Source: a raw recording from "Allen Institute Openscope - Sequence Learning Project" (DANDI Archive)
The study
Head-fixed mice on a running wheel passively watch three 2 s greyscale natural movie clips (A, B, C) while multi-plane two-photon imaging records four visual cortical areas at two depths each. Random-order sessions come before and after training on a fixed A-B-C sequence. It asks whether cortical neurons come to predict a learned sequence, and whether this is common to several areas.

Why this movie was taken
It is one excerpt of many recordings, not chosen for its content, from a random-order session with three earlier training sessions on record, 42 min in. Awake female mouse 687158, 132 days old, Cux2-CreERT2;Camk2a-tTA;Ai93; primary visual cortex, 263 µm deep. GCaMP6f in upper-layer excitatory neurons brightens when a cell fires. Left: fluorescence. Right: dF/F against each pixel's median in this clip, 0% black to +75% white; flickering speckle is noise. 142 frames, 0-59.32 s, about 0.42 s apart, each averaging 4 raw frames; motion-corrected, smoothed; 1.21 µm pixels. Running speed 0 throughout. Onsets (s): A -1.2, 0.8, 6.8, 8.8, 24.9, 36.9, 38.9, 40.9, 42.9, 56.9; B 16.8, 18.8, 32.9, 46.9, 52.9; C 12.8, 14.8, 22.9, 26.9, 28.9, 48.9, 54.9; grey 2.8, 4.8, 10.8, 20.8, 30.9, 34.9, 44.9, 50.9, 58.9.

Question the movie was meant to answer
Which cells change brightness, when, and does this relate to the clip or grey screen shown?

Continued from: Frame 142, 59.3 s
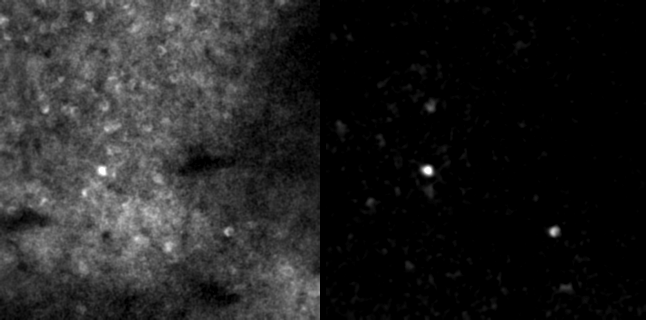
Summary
Upper-layer excitatory neurons in primary visual cortex, driven by relayed visual input and recurrent connections and held sparse by unlabelled inhibitory cells, fired in small, changing groups throughout. GCaMP6f marked bursts with fast rises and decays lasting about a second. A few somata were active at 0.0 s, during A, and one burst in grey from 5.9 s. At 16.4 s, late in C, neuropil and about ten somata rose together for one 0.42 s step; the tissue's fine texture did not change, so this was probably a real surge rather than movement. After near-silence during B and grey (about 19-22 s), a group fired 0.7 s into C, and activity grew into staggered bursts across A and the paired Cs; at 29.4 s about a dozen cells stood out. Activity waned during the repeated As, was nearly absent by 45.4 s, and returned before and during B, with around ten cells bright from 48.4 to 49.6 s. From 48.4 s to the end, one soma left of the central vessel stayed active with one clear dip, near 58.1 s. At 59.3 s it and a cell newly bright in grey dominated a quiet field.

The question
Partly. The movie shows clearly which cells brighten and when, but not that clip identity or grey controls them. The best same-cell recurrences are an upper-left soma bursting within about 0.7 s of the start of C or B (about 27.3, 29.4, 33.2, 49.6 and 53.4 s; silent early in B at 46.9 s and in all Bs and Cs before 26 s); a lower-left soma 0.2-0.4 s into three successive As (39.1, 41.2, 43.3 s); a left soma 1.5 s into the first three Cs (14.3 and 16.4 s, weak at 24.4 s); and another left soma 1.0-1.3 s into the paired Cs (28.2, 29.9 s). Strong bursts at the same moment of one clip in at least two showings occurred in seven cases, against about three when the traces were shifted in time, so some clip drive is likely. Every candidate also failed on other trials. In a one-minute recording of nearly the same plane the next day, these four cells showed no clear response, though others fired. Bursts in grey (5.9 and 32.4 s) and activity spanning several stimuli (48.4-59.3 s) show substantial firing unrelated to a particular clip. In other work, V1 neurons respond to natural movies in sparse, precisely timed but trial-variable episodes (PMC8397750), so one minute is too short to settle tuning. It cannot test learned prediction.

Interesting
1. One neuron stayed active for about 11 s across B, C, grey and A, after a shorter bout at 28.6-29.9 s. It was silent in the next day's minute, so the activity is a passing state rather than permanent calcium overload. Persistent recurrent drive or raised excitability could be responsible. Prolonged activity is well supported, although the display ceiling hides its shape; its cause is unknown. Follow the cell through the session and record its spikes with a targeted electrode.

2. Neuropil signal rose in the later Bs, flashed once at 16.4 s, and fell during other stretches, although the mouse never ran. Arousal or shared visual input could be responsible. A brief epileptiform event is a less likely alternative for the flash: these were seen in 1 of 7 Cux2;Camk2a-tTA;Ai93 mice (PMC5604087). Confidence that the changes are neural is moderate; confidence in any cause is low. Compare neuropil with pupil size, face video, local field potential and a red reference channel.

3. Two lower-left neighbours were active together around 39.1 and 41.7 s, but started at different times, and in the next A only one fired. One may follow A's opening while the other, also active in C at 29.4 s, fires independently. Confidence is low, with three events. Average many A repeats for each cell and measure their correlation in grey after neuropil subtraction.

